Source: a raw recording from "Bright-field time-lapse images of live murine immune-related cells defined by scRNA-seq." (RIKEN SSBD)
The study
The depositors filmed single live mouse cells, then isolated them with an automated cell picker and profiled them by single-cell RNA sequencing, which gave each cell its type. One set covers three cell lines (T cell, leukemia, hematopoietic progenitor); another covers primary blood CD4+ T, CD8+ T and B cells.

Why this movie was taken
It is one recording of many in a collection pairing live images with sequencing-defined cell types, and was not chosen for a particular event. This cell was assigned to the leukemia line; the lines were apparently imaged as a mixture (inferred from the file name). Greyscale bright field, one focal plane, Nikon Ti2-E, 20x objective. There is no reporter: brightness is optical contrast and depends on focus. 30 frames, 1 min apart, 0 to 29 min. The field is a 32 x 32 µm crop, enlarged 4x to 0.08 µm per pixel, with fixed contrast. The crop appears re-centred on the cell in each frame (inferred), so travel across the dish cannot be read. Any other cell in view is of unknown type. No treatment is recorded; medium, temperature and substrate are unknown.

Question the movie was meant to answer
What do the shape, outline and internal texture of a live leukemia line cell look like over about half an hour, and do they change?

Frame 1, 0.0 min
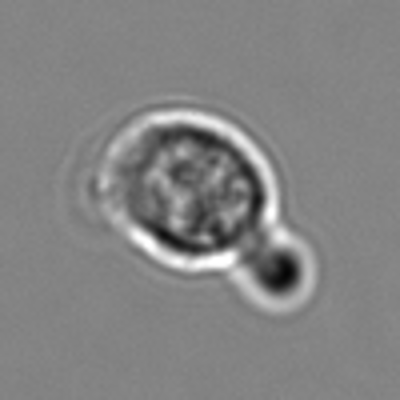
The system is a single living mouse leukemia line cell, a blood-derived cell whose plasma membrane is backed by a thin contractile actomyosin cortex. In leukocytes generally, cortical tension rounds the cell, while local actin assembly pushes out a front, myosin contraction gathers a rear, and weak spots where membrane lifts off the cortex swell into blebs. A large nucleus usually fills most of such a cell, leaving little cytoplasm. With no reporter and no recorded treatment, the movie asks how much shape and internal texture change spontaneously over half an hour, on a cell later typed by its RNA.

At the start the cell looks intact and asymmetric. Its body, about 13-14 µm across, has a crisp refractile edge and a mottled interior, probably nuclear chromatin overlaid by organelles; one focal plane cannot separate them. One flank has a fainter, softer edge, suggesting thinner cytoplasm or a spreading margin. Roughly opposite, a rounded knob several micrometres wide joins the body through a narrow neck. That arrangement fits a front and a uropod-like tail, but the knob could also be a bleb, an apoptotic fragment or an adhering small cell or particle. Whether it retracts, persists or detaches should help distinguish these.

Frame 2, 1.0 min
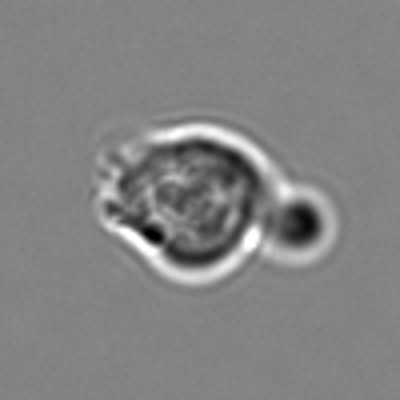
The cell is actively remodelling its surface within a single minute, most strongly at the soft margin. That edge has broken up into small folds and lobes, and the body narrows toward it with a slight waist on one flank. This fits a ruffling, actin-driven front, although small blebs could look similar in one plane. The waist may be local cortical contraction, or the front drawing cytoplasm past the bulkier nuclear region. A compact dark spot now sits at the waist, perhaps a membrane fold, vesicle or lipid droplet.

The knob stays attached at about the same size but has swung around the body to lie more nearly opposite the ruffled margin. The body outline now tapers smoothly into its neck, which favours a uropod-like tail over an adhering particle, without ruling out a bleb or fragment. The interior mottling has also rearranged, by organelle movement, nuclear rotation or a small change of focus.

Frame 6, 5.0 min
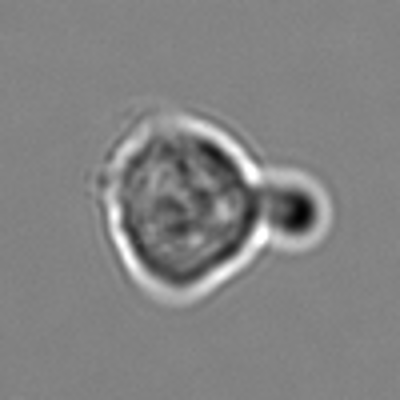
The cell keeps its protrusive activity on the side facing away from the knob, but no single protrusion lasts. Within a minute the folded margin gave way to a thin, pointed process with the body tapering into it. That was replaced by a looping, veil-like fold, then by a faint veil at a neighbouring site while the body rounded up. Now only small remnants remain, and the body has become angular. Such turnover fits actin sheets that assemble, fold and collapse without firm adhesion, with cortical tension pulling the body round between attempts; the process at 2 min could equally be a ruffle seen edge-on.

The knob has stayed attached at nearly constant size through all this, joined by a short, fairly broad neck. In other cells ordinary blebs usually retract within a minute or two, so a uropod-like tail now looks likelier, though a stable bleb or an attached fragment remains possible. The dark spot and waist vanished by 2 min. A membrane fold could unfold that fast, but a vesicle or lipid droplet that merely left the focal plane would disappear in the same way, so the spot stays unidentified.

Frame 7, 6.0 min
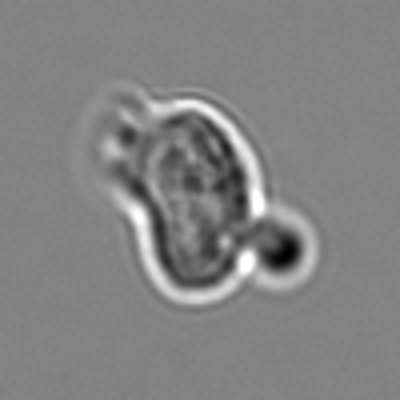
The cell has launched its largest protrusion since the folded margin of the first minutes, again on the side away from the knob. Where only remnants remained, a broad, faint veil now reaches roughly 5 µm from the body, with compact folds near its base. Its low contrast and internal folds suggest a thin ruffling sheet, probably driven by actin assembly, rather than a smooth pressure-filled bleb, though one plane cannot exclude clustered blebs.

The body has narrowed from about 13 to 10 µm and become elongated, with a concave flank beside the veil's base. Cortical contraction could be pushing cytoplasm into the front, but cell rotation could also change the profile. A smooth curved boundary now separates the mottled interior from the veil; it is probably the nuclear edge, with the bulky nucleus staying behind.

The knob keeps its size but now sits nearer one end of the body, on a narrower neck whose dark core runs into the cell. That continuity favours a tail over a merely adhering particle; the narrowing could reflect local constriction or a changed viewing angle.

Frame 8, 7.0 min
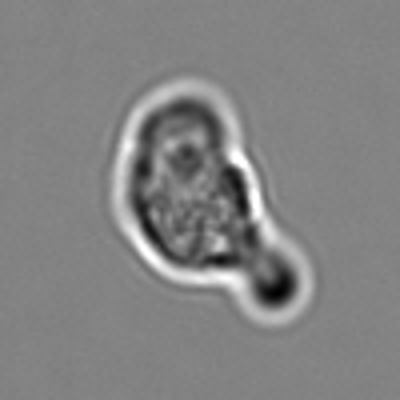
The cell has replaced its thin, folded veil with a thick, smooth lobe and now lies along one axis, front to tail. The blunt end away from the knob is rounded, with a softer edge than the flanks. A shoulder on one side marks where it joins the body. Cytoplasm may have flowed into the protrusion and filled it out, pushed by cortical contraction behind. Alternatively, the veil collapsed and a broad bleb or new front formed beside it; one frame per minute cannot separate these.

A round grey body about 2.5-3 µm across, framed by a paler ring, sits in the front half at the base of the lobe. It could be a nucleolus, in which case the nucleus has moved forward with the cytoplasm, but a vacuole would look similar. Fine granules fill the rear half, possibly organelles gathered toward the tail as in other polarised leukocytes, though a focus change could sharpen them.

The knob's neck has broadened, and the body outline now runs smoothly into it. The narrowing at 6 min was therefore not the start of pinching off, and a uropod-like tail gains support over an attached particle or fragment.

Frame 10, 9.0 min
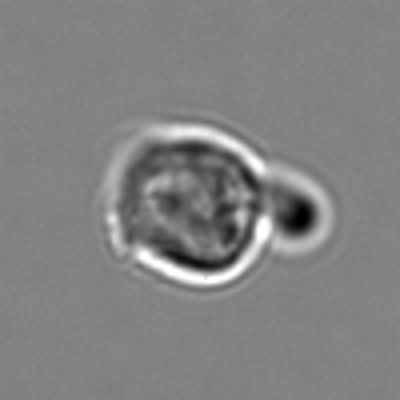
The cell has given up its elongated shape and rounded up, while keeping a front opposite its knob. At 8 min the smooth front lobe was replaced by a granular, ruffled margin with a very faint veil beyond it; by 9 min only a thin, soft rim and a small fold remain opposite the knob, and the body is about 12 µm across. The lobe was therefore not a stable front. Renewed ruffling there fits actin reassembly, followed by collapse under cortical tension.

The knob has turned by roughly 45 degrees, and the front in the same direction by more, perhaps 80. A poorly anchored cell swivelling as a unit could explain part of this, but the front must also have moved along the margin.

At 8 min the knob stretched to nearly 6 µm on a broad, paler stalk, and by 9 min it had shortened to about 4 µm, with the body's edges cutting in more sharply beside it. This fits a deformable tail or bleb, though a stalk tilting in and out of the focal plane would look the same, and an attached fragment remains possible.

A dark curl appeared just inside the neck at 8 min and had broken into patches by 9 min, perhaps a membrane fold, vacuole or organelle cluster.

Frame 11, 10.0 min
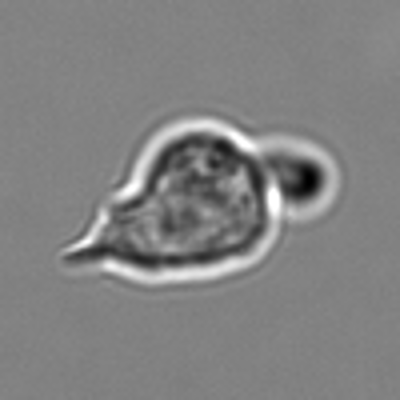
The cell has pushed out again on the side away from the knob, this time as a tapering wedge ending in a pointed process about 3-4 µm long. The soft rim at 9 min has gone, one flank has become concave behind the wedge, and the opposite flank has straightened. Actin assembly probably drives the front while cortical contraction draws the body in behind it. The dark, narrow tip could be a folded ruffle seen edge-on, as at 2 min, or a spike briefly held by the substrate.

The mottled bulk, probably including the nucleus, stays in the rounded rear, and the wedge holds finer, paler texture, as expected if mainly cytoplasm has moved forward. The dark patches near the neck have dispersed or shifted, so they were not a fixed structure.

The knob keeps its size and remains almost directly opposite the front. The body's edge has closed across much of its base, but a grey neck still joins it along one flank, as at 2 min. The knob has therefore bent to one side on its neck rather than visibly separated; a tail, stable bleb or attached fragment all remain possible.

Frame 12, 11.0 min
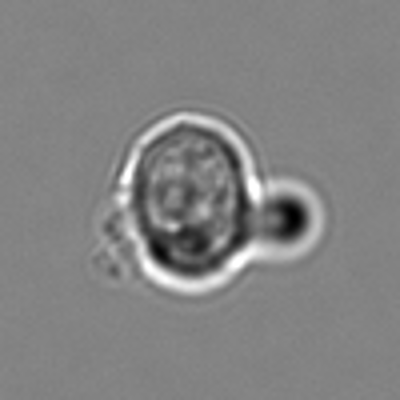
The cell has withdrawn its wedge within a minute and pulled itself into a compact oval, about 9 by 12 µm, probably through cortical tension once actin assembly no longer supported the front. The pointed process left no drawn-out strand, so any hold on the substrate was brief. A faint, finely folded veil remains opposite the knob, extending about 3 µm from the body. It could be the collapsed front or a fresh ruffle, but that side is still the protrusive one, although the body's long axis now lies across the front-to-tail line.

A smooth oval contour encloses much of the mottled interior, possibly the nuclear boundary, with dark material gathered near one end of the body. Organelles displaced during retraction could explain this, as could cell rotation or a focus change.

The knob keeps its size but sits elsewhere along the flank. A short, broad grey bridge now joins it squarely to the body instead of along one side, so the neck bends and straightens within a minute; a tail, stable bleb or attached fragment all remain possible.

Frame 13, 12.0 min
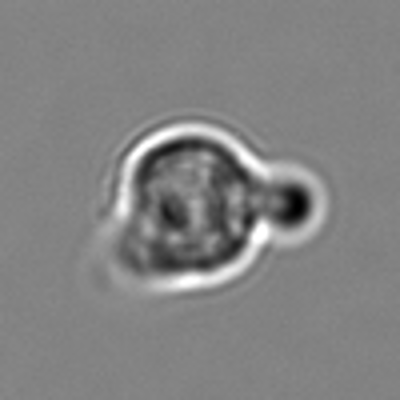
The cell is pushing out again on the side facing away from the knob, and its body has changed from an oval lying across the front-to-tail line to a rounder shape, about 11 µm each way, with one corner drawn toward the front. There the crisp edge gives way to a soft, low-contrast margin, and a smooth, faint veil replaces the folded one. Actin assembly is probably spreading a thin sheet while cytoplasm moves in behind it, although a shallow bleb or an out-of-focus edge could look similar.

The knob keeps its size, but the body now tapers into its neck on one flank, and grey, granular material runs through the neck with no continuous dark edge across it. This again favours a tail sharing cytoplasm with the body, though a bleb connected by an open neck would look the same.

The smooth inner contour and the dark material at one end have gone, and a dark patch lies more centrally. Cell rotation or organelle movement could explain this, and the contour's identification as the nuclear boundary remains unproven.

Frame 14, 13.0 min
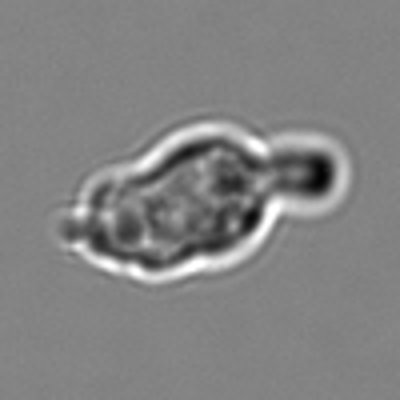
The cell has stretched along its front-to-tail axis within a minute, from a round body about 11 µm across to one roughly 14-15 µm long and 8-9 µm wide. The faint veil has been replaced by a thicker, crisp-edged, lobed front containing granular material, so cytoplasm has probably moved forward, drawn by actin assembly or pushed by cortical contraction. Concave flanks behind the front fit local squeezing, while the mottled bulk, probably including the nucleus, stays behind. A small bud, about 1.5-2 µm wide, sits at the leading tip on a pinched base; it could be a bleb or a folded remnant of the veil.

The knob has stretched again, as it did at 8 min: it now projects about 5 µm as a parallel-sided cylinder, its broad base open to the body and its width little changed. Repeated stretching argues against a rigid particle and favours a tail or bleb sharing cytoplasm with the cell. The tail may have lengthened, or rotation may have brought a tilted stalk into the focal plane.

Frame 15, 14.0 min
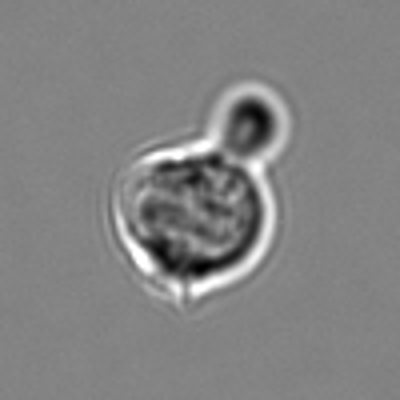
The cell has undone its elongation within a minute, pulling its lobed front into a nearly round body about 11 µm across. This resembles the collapses at 9 and 11 min: cortical tension probably recovers the round shape once actin assembly or pressure no longer supports the front. Only a fine point, about 1 µm long, remains roughly opposite the knob, perhaps the retracted bud or a briefly held membrane fold. Dark material is concentrated just inside it, possibly folded membrane and cytoplasm drawn in with the front. A softer flank beside it may be thin cytoplasm.

The point and knob have both shifted around the body in the same direction, by roughly 45-70 degrees, again suggesting that a weakly anchored cell swivelled with its polarity largely kept.

The knob has changed from a cylinder to a slightly wider oval with a paler centre and a narrower base. Grey material still bridges that base, so it has not visibly detached. Its deformability further weakens the rigid-particle reading, but a tail, bleb or soft fragment remains possible, and tilt may contribute.

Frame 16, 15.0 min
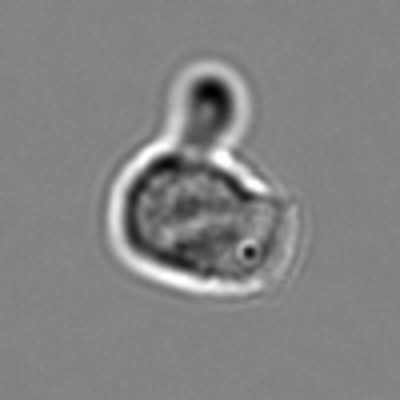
The cell has pushed out again within a minute, as a broad, blunt lobe that lengthens the body from about 11 to 13-14 µm. The crisp edge gives way at the lobe to a soft, low-contrast margin with pale cytoplasm behind it, probably a thin front driven by actin assembly, though a shallow bleb could look similar. The fine point and its dark material have gone. This front lies roughly 100 degrees from the knob rather than opposite it. The knob swung only about 30 degrees, so simple swivelling does not explain the new position, and my fixed front-to-tail axis now looks too strong.

A round, sharply ringed dark body, about 1 µm across, has appeared near the front. It could be a vacuole, perhaps a macropinosome from a closing ruffle, a lipid droplet entering focus, or a projection seen end-on.

The knob has elongated again to about 6 µm with a broad grey stalk, so its lengthening is reversible; a tilting tail or deformable bleb fits better than a rigid particle.

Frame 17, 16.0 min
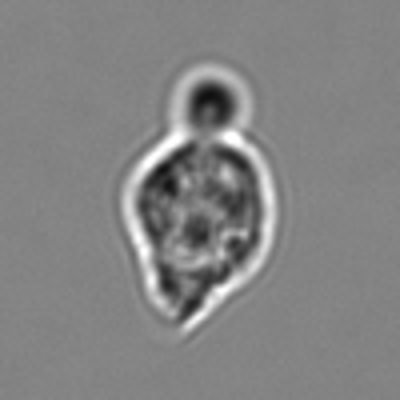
The cell has withdrawn its broad side lobe within a minute and built a tapering wedge almost opposite the knob, lengthening the body to about 14-15 by 10-11 µm. The knob has kept its direction from the body, so swivelling in the plane does not explain the move. Actin assembly probably collapsed at one site and restarted at another, or slid along the margin, although rolling about the long axis could contribute. The 15 min front was therefore a brief excursion, and the protrusive bias away from the knob is loose rather than lost.

Dark streaks line the wedge, perhaps folded membrane or cortex, and a pale curved boundary separates it from the mottled bulk, possibly the nuclear edge. The sharply ringed dark body has gone; a dark patch beneath a bright arc near one flank may be the same structure displaced or defocused.

The knob has shortened again to a sphere about 4 µm across. Its neck is narrower but still bridged by grey material, so this is reversible remodelling or tilt, without visible detachment.

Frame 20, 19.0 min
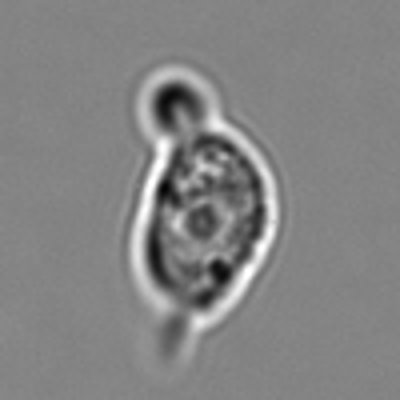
The cell has kept its front roughly opposite the knob for four consecutive frames while rebuilding it each minute, so the protrusive bias has held since the side lobe at 15 min. The wedge became a short, two-lobed front beyond a waist at 17 min, then a longitudinally pleated wedge at 18 min. The body is now a smoother oval with a blurred process about 4-5 µm long. Local actin assembly and folding, with cortical contraction behind, probably drive these changes. The blur suggests a process lying outside the focal plane, so weakly attached if at all, though a thin sheet could look similar.

At 17 min the knob changed from a smooth dark lump nearly 4 µm wide to a sharply outlined body about 3 µm wide with granular contents, then reverted by 18 min on a pale stalk. It probably swung briefly into focus, so it usually lies above or below the body's plane, and tilt contributes to its apparent size and length. Its texture resembles cytoplasm with organelles, which favours a tail, bleb or cell fragment over a solid particle.

A round grey body about 2.5-3 µm across stands out centrally, near a dark patch seen at 16 min and similar to the body at 7 min. It may be a nucleolus, but a vacuole is possible. The dark spots near the front changed position and form, so I cannot follow them as one organelle.

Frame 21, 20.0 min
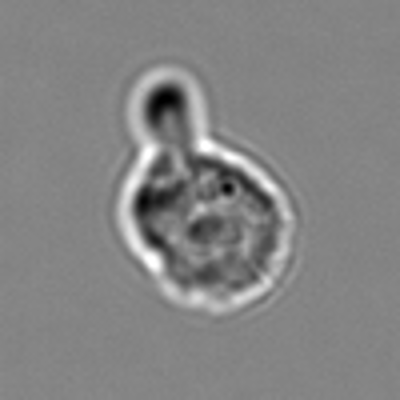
The cell has ended its run of tapering fronts by drawing the blurred process fully in and rounding up, from an oval about 14 by 10 µm to a body about 12 µm across. Cortical tension probably drove this, and the lack of any trailing strand again argues for weak attachment. The margin away from the knob is now softer and finely scalloped, so small ruffles or shallow blebs may persist there.

The knob has lengthened again to about 6 µm, and a pale streak runs from its broad stalk into the body, supporting shared cytoplasm. It also lengthened at 13 min, when the body stretched, so its length does not simply follow body shape; cytoplasm squeezed in by contraction, or tilt, could explain it.

The central grey body remains but is now oval, which fits a nucleolus in a turning or deforming nucleus without proving it. A sharply ringed dark spot, about 1 µm wide, lies nearer the knob end, possibly a vacuole or lipid droplet; I cannot link it to the one at 15 min.

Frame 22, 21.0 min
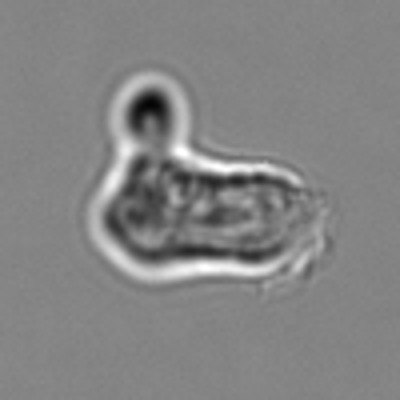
The cell has stretched its main body further than at any earlier time, from about 12-13 µm across to roughly 18 µm long, including its veil, and 8-9 µm wide; at 19 min a similar total length came from a narrow process. Its nearly parallel flanks fit cortical contraction squeezing the sides while actin assembly extends the front. There the crisp edge breaks into a thin veil with fine, sharp folds, more like a ruffling sheet than a smooth bleb.

The central grey body has stretched along the same axis, to about 5 by 1.5-2 µm, inside pale, oval contours in the front half. If these mark the nucleolus and nucleus, the nucleus is deforming with the cell and has moved forward, as it may have done at 7 min. Granular material fills the rear near the knob, as in other polarised leukocytes. The ringed spot is no longer distinct.

The knob has shortened slightly and remains open to the body, but it sits on the flank near the rear, about 120 degrees round from the new front and well off the body's long axis. A simple uropod at the rear tip therefore fits less well here.

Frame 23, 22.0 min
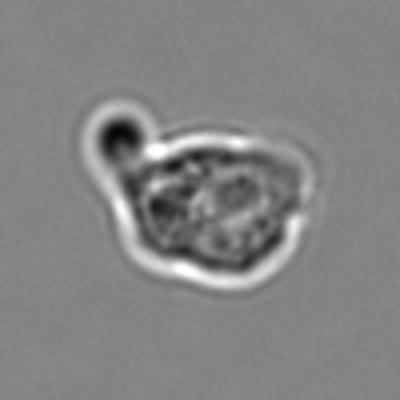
The cell has recovered from its longest stretch within a minute, shortening to about 14 µm and widening to about 11 µm, probably as cortical tension pulled the body back once the front lost support. The folded veil is gone. In its place is a shallow, smooth lobe with pale, nearly texture-free cytoplasm and a weak edge, ending at a sharp notch. This looks more like a low bleb or thin cytoplasmic front than a ruffle, though one plane cannot decide.

The grey body has relaxed with the cell, from a narrow streak to an oval about 4 by 3 µm, still framed by pale contours in the front half. Such reversible deformation fits a nucleolus in a soft nucleus, but a vacuole or rotation could look similar. Dark granular material remains at the rear.

The knob now projects from the rear corner, and one flank runs smoothly into it, which again looks tail-like. However, it and the front have turned together by about 25 degrees, so the lobe still lies only about 120 degrees round from it. The off-axis arrangement of 21 min has persisted, and a stable bleb remains as possible as a uropod.

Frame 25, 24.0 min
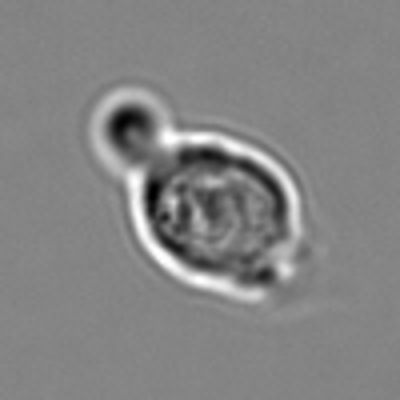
The cell has swapped its smooth, shallow lobe for a thin ruffling front, now almost directly opposite the knob. By 23 min it had drawn the lobe in, leaving only fine beads along a narrowed corner, while a barely visible arc about 5 µm outside the adjoining flank hinted at a very thin sheet. By 24 min the crisp edge at the corner had opened into a very faint veil reaching about 4-5 µm out, with compact folds at its base. New actin assembly probably spreads this sheet. The rest of the body keeps a smooth, convex outline, without the squeezed flanks of 21 min, so the front can extend without visible whole-cell elongation.

The knob lengthened along one flank at 23 min, then shortened onto a broad neck bridged by grey material. This again favours shared cytoplasm, in a tail or stable bleb.

The central grey body is no longer distinct; curved contours and mottling fill the interior instead. Rotation or a focus change could hide a nucleolus, but I can no longer follow it, so that identification weakens.

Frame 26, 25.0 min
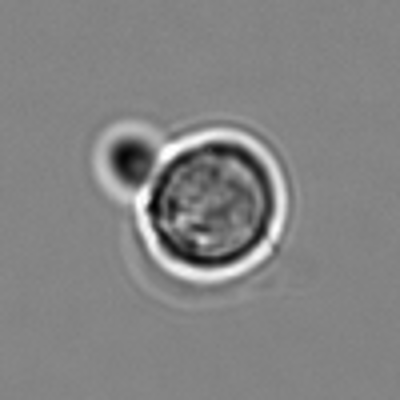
The cell has pulled its body into the most regular sphere so far, about 12 µm across, probably through cortical tension acting evenly around a margin that no longer bears folds. The crisp edge has closed over the gap where the front opened at 24 min, leaving only a small notch with a dark fleck, almost directly opposite the knob, so the polarity is reduced to a trace rather than lost.

Rounding has not removed all the thin membrane. A very faint, smooth contour lies about 2-3 µm outside the flank next to the notch and runs round toward the knob side. It is probably the veil spreading sideways as a thin sheet, although an optical fringe could contribute; its wider spacing on this flank favours a real structure.

The knob has shortened to a compact oval, and a bright line now separates it from the body's unbroken dark edge along its whole base. This is the closest it has come to looking detached; even at 10 min a grey neck remained on one flank. A pinched neck, a tilt that hides the neck, or real severing would look alike in this one frame. The interior has rearranged again, without a recognisable grey body.

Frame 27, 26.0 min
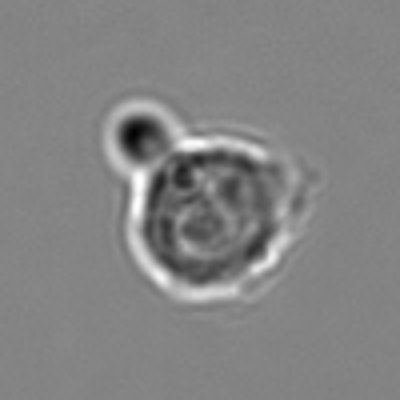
The cell has broken its near-perfect sphere within a minute by reopening a ruffled front, although its body stays about 12 µm across. The crisp edge now gives way along a broad arc on the far side from the knob, where a pleated veil with small dark folds reaches about 2-3 µm out. Actin assembly probably restarted there as even cortical tension was lost. The knob and the strongest folds have shifted around the body in opposite directions, so a whole-cell swivel cannot explain the new front. The thin outer contour seen at 25 min has largely gone from its flank, consistent with a short-lived sheet.

The knob has rounded up, and grey material again bridges its base, so the bright line at 25 min did not mark lasting detachment; the neck had been squeezed or tilted out of view.

A grey body about 3 µm wide, framed by a pale ring, is visible again, along with a dark spot near the knob. It could be the earlier nucleolus-like body returning to focus, but a vacuole remains possible.

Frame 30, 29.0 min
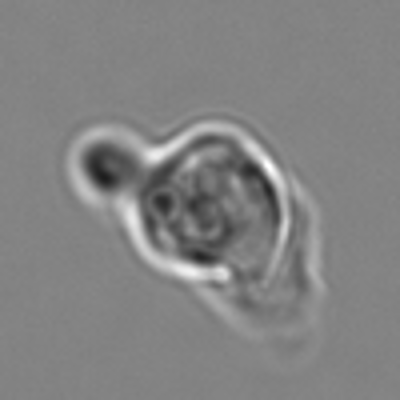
The cell ends the recording with its largest front yet, after two smaller attempts. It lengthened into a notched, ruffled front at 27 min, then rounded up by 28 min with a folded veil along the neighbouring flank. Within the next minute a thin sheet spread about 6-7 µm beyond the body and wrapped part of that flank, giving a total length near 20 µm without the knob. The crisp edge opens into this sheet and pale, even cytoplasm fills the space behind it, so actin assembly probably extends the sheet while cytoplasm moves forward.

The knob lies on the far side, about 135 degrees round from the sheet, on a broad neck into which the body tapers. It has grown paler and softer since 26 min, probably by moving further out of focus. Its persistence for 29 min without lasting detachment favours a uropod-like tail or stable bleb; an apoptotic fragment is less likely.

A dark spot near the knob stays recognisable from 27 to 29 min, broadening as if defocused, which suggests a vesicle or lipid droplet. Overall, shape and texture change every minute, while the loose front-to-knob polarity mostly endures.

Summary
This leukemia line cell behaves as a weakly anchored, spontaneously polarised leukocyte. Actin assembly probably extends thin ruffling sheets on one side, cytoplasm moves in behind them, and cortical tension rounds the body again when a front fails. Neither actin nor myosin was labelled, so this mechanism is inferred.

The cell began as an asymmetric body about 13-14 µm across, with a soft margin roughly opposite a knob. Fronts came and went within a minute or so: a veil at 6 min, a smooth lobe at 7, a wedge at 10 and a lobed front at 13. The cell rounded at 9, 14, 20, 25 and 28 min. It stretched to about 18 µm at 21 min and ended at 29 min with its widest sheet, near 20 µm long. Fronts mostly formed away from the knob, usually 135-180 degrees round from it, but a lobe at 15 min lay only about 90 degrees away and the fronts at 21-22 min about 120. The knob repeatedly appeared longer or shorter, partly perhaps by tilting, and looked cut off only at 25 min, with its neck visible again a minute later. This favours a uropod-like tail or stable bleb.

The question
The movie answers the question clearly for outline and only partly for internal texture. The cell has a crisp edge that opens into soft or veiled fronts, and it carries a persistent knob. Its shape changes within a minute, from round (14 and 25 min) to elongated (13 and 21 min) to broadly spread (29 min), without settling into a steady form. The interior stays mottled, but its pattern is no longer recognisable a minute later even when in-plane turning is allowed for; organelle movement, rolling and focus change cannot be separated, and nucleus and vesicles are not firmly identified. Three other recordings assigned to this line differ: one cell kept a granular tail on a trailing fibre for about 20 min, one made short spikes and folds around a round body, and one stayed mostly round in a pair. Ruffling and tails are therefore not unique to this cell, but so few cells cannot define the line.

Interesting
1. The knob turned by roughly 200 degrees around the body between 0 and 29 min, with back-swings of about 45 degrees (5 to 7 min) and 30 degrees (23 to 27 min). The front followed only loosely, by roughly 115 degrees. The turn is clear; its cause is not. The cell could be steering, swivelling on a small attachment or drifting in flow. The cell with the trailing fibre kept its axis while the fibre was in view, which fits weaker anchoring here. Uncropped tracks, fixed beads and an adhesive substrate would separate these.

2. The knob outlasted every front. It appeared sharp and granular only at 17 min, so it probably contains cytoplasm and usually sits out of focus. It may be a uropod that keeps a memory of polarity while fronts are rebuilt; in neutrophil-like cells, myosin II makes a strong rear refractory to new front signals (PMC8595366). I am moderately confident that it shares cytoplasm with the body, less so that it is a uropod. Labelled ezrin, myosin and membrane, with annexin V and z-stacks, would test tail, bleb and apoptotic fragment.

3. A central grey body recurred at 7, 16, 19, 20, 22 and 26 min, and a similar one narrowed as the cell stretched at 21 min and widened at 22 min. This could be a nucleolus in a soft nucleus, with low confidence because a vacuole or rotation could look similar. A live DNA dye with a nucleolar marker would decide.

